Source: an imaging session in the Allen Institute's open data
# Four still pictures, two rings of activity: visual cortex in a mouse that has not yet learned its task

For an hour this mouse looked at four motionless patterns of stripes, each held for many seconds. One might expect its primary visual cortex to give four responses, each fading soon after it began. Instead, activity stayed strong for as long as a picture lasted, and about one cell in six grew more active as the seconds passed. The same picture could also recruit almost unrelated sets of cells on different occasions. That variation was orderly: the responses to each orientation lay on a ring, along which the population drifted and sometimes jumped. The likeliest reading is that these neurons report where the stripes fall on the retina, and that the eye keeps moving.

## The circuit and the experiment

Primary visual cortex receives the retinal image through the thalamus, mainly in layer 4, and passes it up to layers 2 and 3. Layer 1, at the surface, holds a few inhibitory cells among the dendrites of deeper neurons. Many cortical cells prefer one orientation. The classical simple cell also cares about spatial phase, meaning where the light and dark stripes fall within its receptive field. The complex cell does not.

The animal was a 15-week-old male whose neurons, excitatory and inhibitory alike, made the calcium indicator jGCaMP8s, tethered to ribosomes to concentrate it in cell bodies. Eight planes, 400 µm across and 40 to 308 µm deep, were imaged about 9.5 times a second. They held 2,801 cells once likely duplicates were removed. Responses below are given as fluorescence above baseline, in percent.

This was an early stage of change-detection training, which uses static, full-screen gratings (Groblewski et al., 2020, Frontiers in Behavioral Neuroscience). The grating turned by a right angle 364 times, typically every 8.5 s, with no blank between. A lick within a second earned water. Each orientation came in two versions, here A and B, half a rotation apart. I take these to be the same stripes with black and white exchanged, and I follow the usual convention for which pair is vertical. The pictures themselves were not available, nor was eye position.

The mouse showed no sign of knowing the rule. It licked in time on 18 of 332 test changes (5%) and on 1 of 30 sham changes (3%). It even left 12 of its first 21 free rewards unlicked for at least 4 s, and began to collect them reliably only after 42 minutes. Its cortex had the information all along. Within about 0.15 s, the population distinguished a change from an unchanged screen on 99% of held-out trials. It also identified the new version on 90% of vertical trials and 98% of horizontal ones, having been at chance just before.

## 1. Two pictures give a whole ring of responses

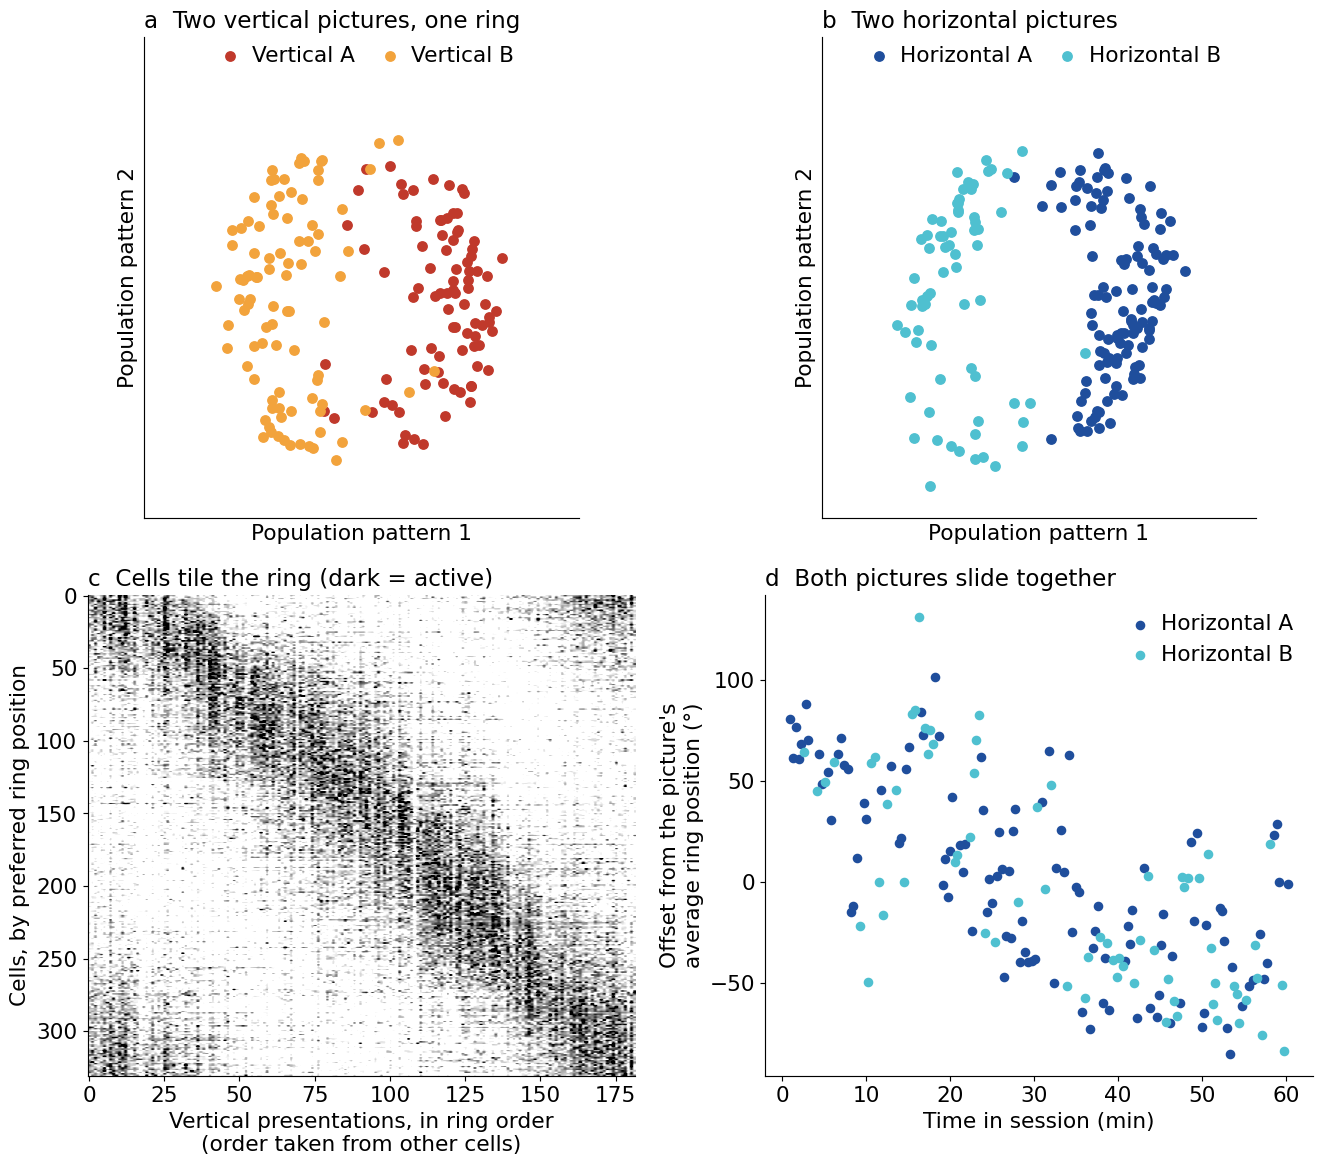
Each dot in panels a and b is the population's sustained response, 2 to 6.7 s into one presentation. Versions A and B sat on opposite sides, 177° apart for vertical stripes and 172° for horizontal, where 360° is one circuit of the ring. Yet each version spread along an arc, and almost half of all presentations lay more than 45° from their expected place. Shuffling each cell's responses among repeats of the same picture collapsed the ring into two separate clumps. The arcs therefore come from cells varying together.

Two sets of cells in alternate planes agreed closely on each presentation's displacement, with correlations of 0.99 for vertical and 0.94 for horizontal stripes. Ring position predicted single cells about three times better than the identity of the picture did. Averaged over all cells, it explained 10% and 13% of held-out response variance for the two orientations, against 3% and 4% for the picture, and 6% for picture and running together.

In all, 1,227 cells (44%) were ring-tuned, meaning that a position read from other cells explained over a fifth of their variance. Their preferences covered the whole circle (panel c). On average they reached 30–33% at their preferred position, half that about 60° away, and 1% on the opposite side. The surrounding tissue showed only about a twentieth of the modulation seen in the cell bodies.

Ring position could override the picture altogether. Two showings of the same vertical picture gave patterns that correlated at 0.30 when they landed at the same place, and at 0.00 when they landed over 90° apart. Opposite pictures that happened to land at the same place correlated at 0.28.

This is how a population of simple cells should behave. Sliding a grating by one full period restores the original image, so its phases form a circle, and exchanging black and white moves it halfway round. Much of what would pass for unreliability in any one of these cells is a signal that it shares with hundreds of others.

## 2. The population jumps and drifts as a moving eye would make it

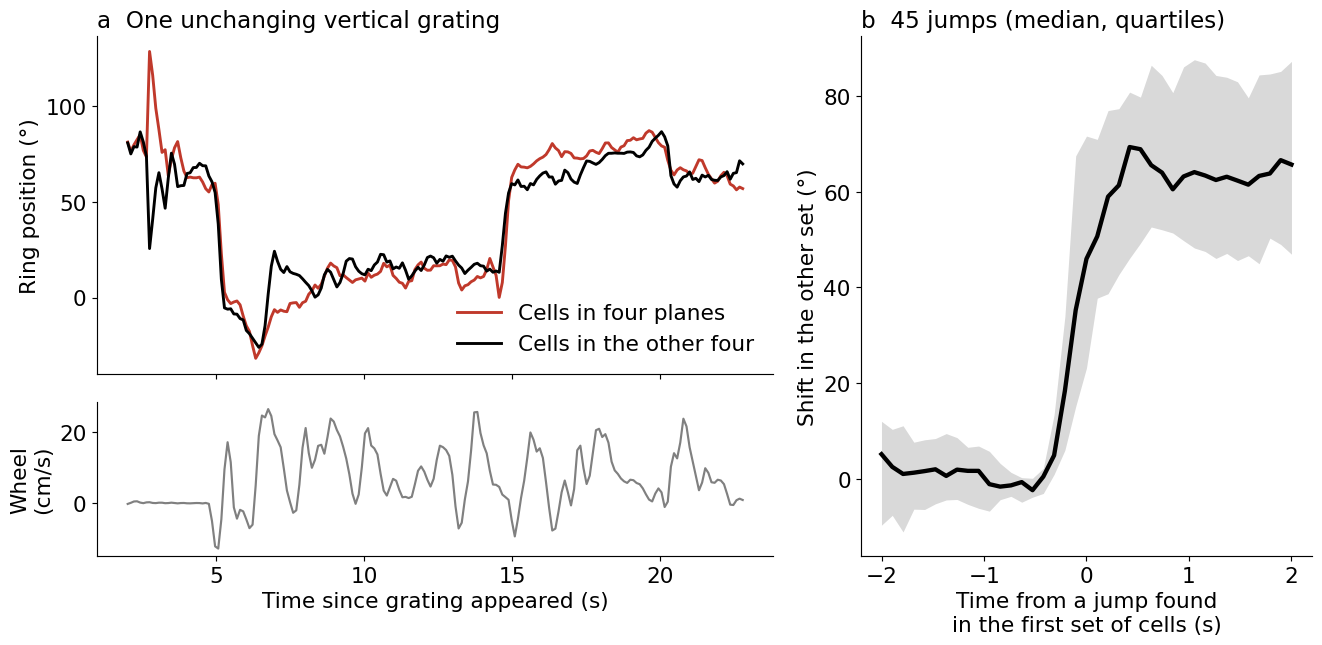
While a vertical grating stood unchanged, the population sometimes leapt to a new ring position within about half a second and stayed there. Cells in four planes made 45 such jumps of more than 45°, with a median of 67°. Cells in the other four planes jumped the same way all 45 times, by a median of 66°.

Jumps came about four times a minute while the mouse moved on its wheel. They were rare in stillness, when the ring signal was also weaker and harder to follow. They were roughly four times more frequent on vertical than on horizontal stripes, at about 3 against 0.8 a minute overall. Other work shows that head-fixed mice make mainly horizontal saccades, which accompany attempts to turn the head (Meyer et al., 2020, Current Biology). A horizontal saccade shifts vertical stripes across the retina and leaves horizontal ones nearly unchanged, which would explain the asymmetry.

Jumps came with a burst in the population average of about 3%, about as large as the burst after a real change of grating. Some of this may reflect the accompanying body movement. Even so, total activity here would be a poor guide to when to lick.

The population also drifted slowly. Between the first and last quarter hour, the horizontal responses slid about 80° around their ring (first figure, panel d) and the vertical responses 47°. Successive showings of A and B were displaced in the same direction, with correlations near 0.6, as a shared shift of the image requires. The imaging planes moved by no more than 1.5 µm in depth.

Gaze remains an inference, and it does not explain everything. The larger slow drift was for horizontal stripes, which would require a gradual vertical shift of the eye. And horizontal responses matched for ring position were still less alike when over 30 minutes apart (0.28) than when under five minutes apart (0.38). Some other slow change was also at work.

## 3. Activity passes from early cells to cells that build for seconds

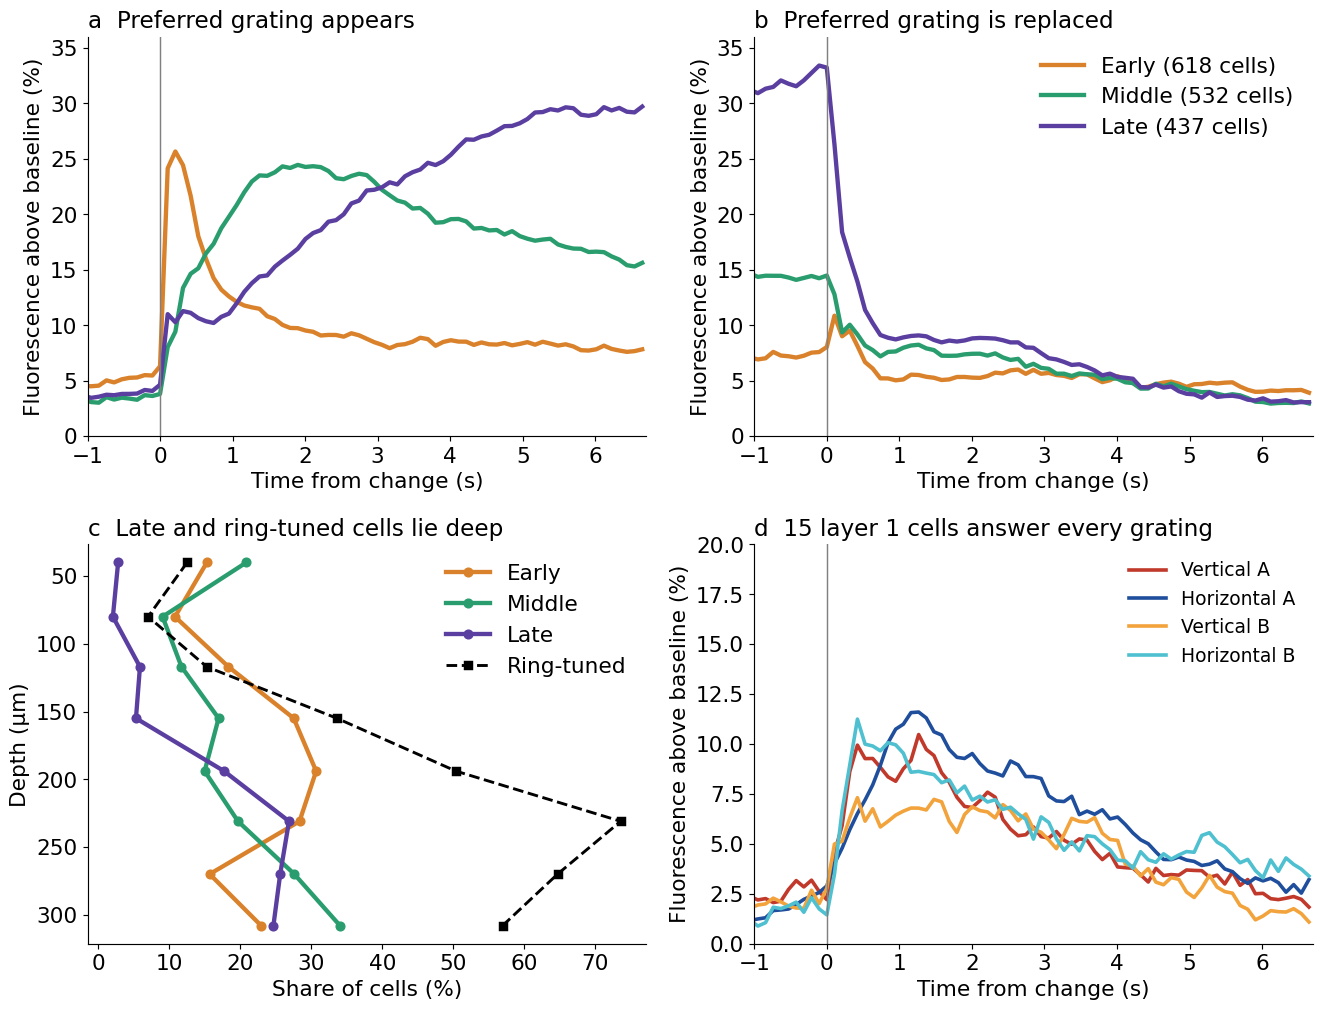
Of 1,587 strongly driven cells, 618 responded most in the first half second, 532 between 1 and 3 s, and 437 after 4 s. These groups are slices of a continuum, but over 90% of early and late cells still favoured the same end of the presentation in held-out trials. The pattern that distinguished version A from B at onset correlated about 0.5 with the pattern after 4 s, although each was highly reproducible, at 0.87 and 0.97. The cells describing one unchanging picture at its start thus only partly overlapped with those describing it seconds later.

Early cells peaked at 0.2 s and soon fell back (panel a). Late cells took one to two seconds to get halfway up and averaged 28% after 4 s. During the 42 longest presentations they went on to 37% after 10 s. Yet they lost half their response within about a quarter of a second when the grating was replaced (panel b), so a sluggish indicator cannot account for the climb. They also climbed when the mouse was still, reaching 24% against 32% during movement, and when ring position held steady.

Late cells could respond quickly under other conditions. When a jump carried the population onto their preferred position, they completed 83% of their three-second rise in the first 0.3 to 0.8 s. After a real change that landed at the same position, the same cells completed only about half. This comparison rests on 31 jumps, picked for their abruptness in other cells, and the late cells were already partly active beforehand. It suggests that the delay depends on what the cells have just seen and is not a fixed slowness of these neurons.

Slowly growing responses are known from drifting gratings. There they depend on the balance between inhibition from parvalbumin cells and from somatostatin cells (Heintz et al., 2022, Nature Communications). A similar gradual release from inhibition is a plausible mechanism here, although this recording cannot identify those cell types.

## 4. Ring-tuned cells lie deep, with their preferences intermixed

Ring-tuned cells made up 7% of the population at 80 µm, 34% at 155 µm and 74% at 231 µm, then 57% at 308 µm (panel c above). Late cells followed a similar course. They were 12% of the strongly driven cells at 80–155 µm and 35% of those at 231–308 µm.

The upper planes had weaker signals relative to noise, which exaggerates this gradient. It persisted among the quarter of cells with the cleanest signals, however. There, 52% of upper and 79% of deeper cells were ring-tuned, and the late shares were 18% and 43%. The sustained, ring-tuned signal is thus strongest in the deeper planes, nearer the thalamic input layer, although layer boundaries were not measured.

Much of the difference arose because few upper cells sustained a large response at all. Among cells that held more than 20%, ring tuning was common at both levels, at 69% and 85%. My guess is that higher cells adapt more, and perhaps also pool inputs of different phases.

Across the cortical surface, preferences were almost fully intermixed. On a scale where 1 means identical ring preference and 0 means unrelated, vertical-tuned neighbours within 20 µm scored 0.11, and more distant pairs 0.04 or less. Horizontal-tuned pairs showed a faint gradient, from about 0.09 within 80 µm to 0.03 beyond 250 µm. Cells directly above one another in adjacent planes scored about 0 for vertical and 0.1 for horizontal stripes. A small patch of this cortex therefore contains cells ready for any position of the stripes.

## 5. A few layer 1 cells answer all four pictures for several seconds

Cells that answered every picture were proportionally commonest in the sparse top plane. At 40 µm, 15 of 72 cells (21%) showed a prolonged rise after changes to each of the four pictures. Only 2.6% of cells below did so, though these numbered about 70 and responded about twice as strongly. In the top plane the average response peaked at 1.3 s, about 8% above its starting level, and had halved a little after 3 s (panel d above). It was absent after sham changes and barely present in the surrounding tissue. Not all the cells at this depth were so even-handed. One of the strongest waited half a second, peaked near 2 s and clearly favoured one horizontal picture.

The broad response depended on the animal's state. It averaged 6.9% during movement and 2.6% when the mouse was still, unrewarded and not licking. These cells may therefore combine visual input with arousal.

Their depth suggests that they are inhibitory. In auditory cortex, one class of layer 1 interneuron delivers prolonged inhibition to the distant dendrites of pyramidal cells (Abs et al., 2018, Neuron). The signal here fades over the same seconds in which the late cells climb, but the session gives no sign that it holds them back. Late cells still climbed slowly in stillness, when the layer 1 response was small. And after changes with a larger layer 1 response they were, if anything, more active in the first two seconds.

## 6. A removed grating leaves its negative behind

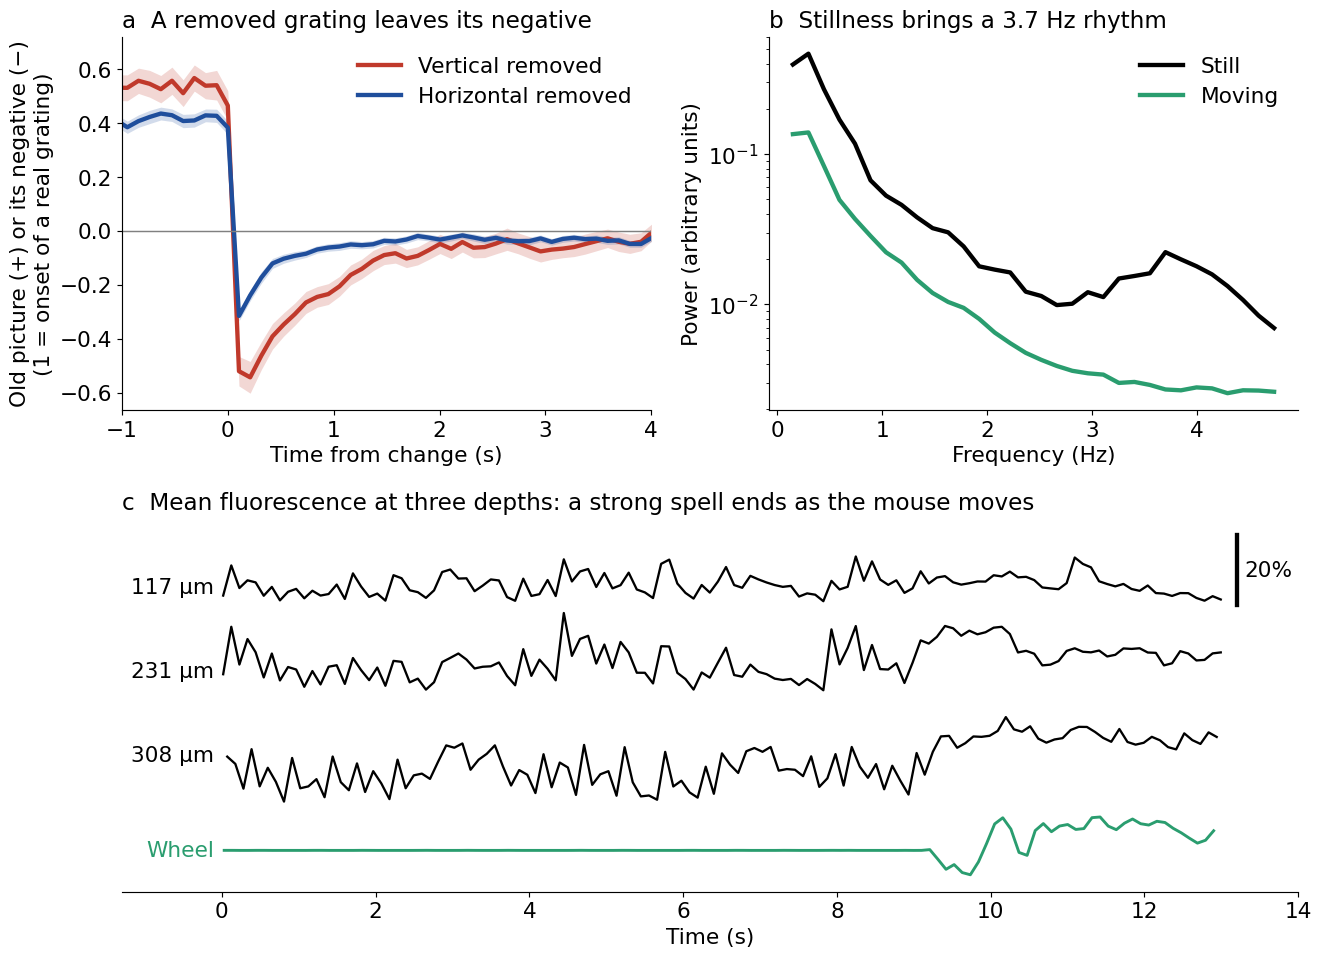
When a grating was replaced, the cortex briefly responded in part as though the opposite version of it had appeared (panel a). Removing vertical A evoked part of the onset pattern of vertical B, even though the screen now showed horizontal stripes. Over the first half second, this negative was roughly 45% as strong as a real onset for vertical gratings and 19% for horizontal ones. It had the reversed sign on about 80% of individual changes and had largely faded by 2 s. After horizontal gratings, the middle cells followed with a slower negative of their own, about 30% of their usual response at 1 to 3 s.

The quick reversal was strongest in the early cells. Among those sensitive to ring position at both appearance and removal, 70–76% switched to the opposite half of the ring. Lingering calcium would preserve the old pattern and could not invert it. Only 32–39% of late cells switched, but the calcium left by their large responses could hide a small reversal.

The probable mechanism is ordinary adaptation. To a cell accustomed to a dark stripe, the stripe's removal is a brightening, much like the arrival of a light stripe. Early cells thus signal something like the difference between the new picture and the old one. Longer exposure did not measurably strengthen the negative, which suggests that it is largely established within about 7 s, the shortest exposure tested.

A weaker trace of the past lasted much longer. The previous grating's version could be read from the population on 92–98% of held-out trials just after the change, and on 74% at 5 to 6.7 s. Shuffled sequences never exceeded 61%. Slow adaptation could produce this without any active memory.

## 7. In stillness a 3.7 Hz rhythm interrupts the picture

The mouse was still for 23% of the session and clearly moving for 53%. During stillness, the whole imaged column sometimes pulsed at 3.7 Hz (panels b and c). Strong episodes typically lasted about a second and filled roughly a fifth of still time, by a threshold that only 0.5% of moving time exceeded. Power near this frequency was 3.5 times higher in stillness than in movement at 40 µm, and about ten times higher at 308 µm. Somewhat slower fluctuations grew too, but only two- to threefold.

The rhythm was nearly simultaneous at all depths and unrelated to vibration of the wheel. Almost every cell brightened in step, whereas tissue movement should brighten some and dim others. Such uniformity may partly reflect shared background light, so it does not prove that every cell fired on each cycle.

The picture's representation weakened during these episodes. Relative to movement, the strength of the ring signal was 71% in ordinary stillness and 42% during the rhythm. Other work ties 3–5 Hz oscillations in mouse visual cortex to the loop between thalamus and cortex (Nestvogel and McCormick, 2022, Neuron), and finds that they reduce neurons' responsiveness (Einstein et al., 2017, Journal of Neuroscience). A plausible explanation, untested here, is that a rhythmically bursting thalamus relays a steady image poorly.

Body movement also accounted for most of what looked like a licking signal. In all, 349 cells brightened when bouts of licking began, but fewer than a tenth of them clearly did so once wheel movement was allowed for.

## What this session adds

In this one mouse, before the task had been learned, the upper layers of visual cortex carried at least three descriptions of a static scene. Early cells reported how the picture had just changed, including the negative of what had gone. Deeper, slower cells held a growing report of ring position, probably the present phase of the stripes on the retina. A few cells, proportionally commonest in layer 1, signalled that some change had recently happened.

The measurements also suggest what learning has to overcome. Of the reliable differences among the four sustained responses, 57% concerned the A or B version, which is irrelevant to reward, and only 43% concerned orientation. To earn water, downstream circuits must ignore travel around a ring and respond to a switch from one ring to the other. Whether training changes these cells or only how they are read is something a single session cannot say.

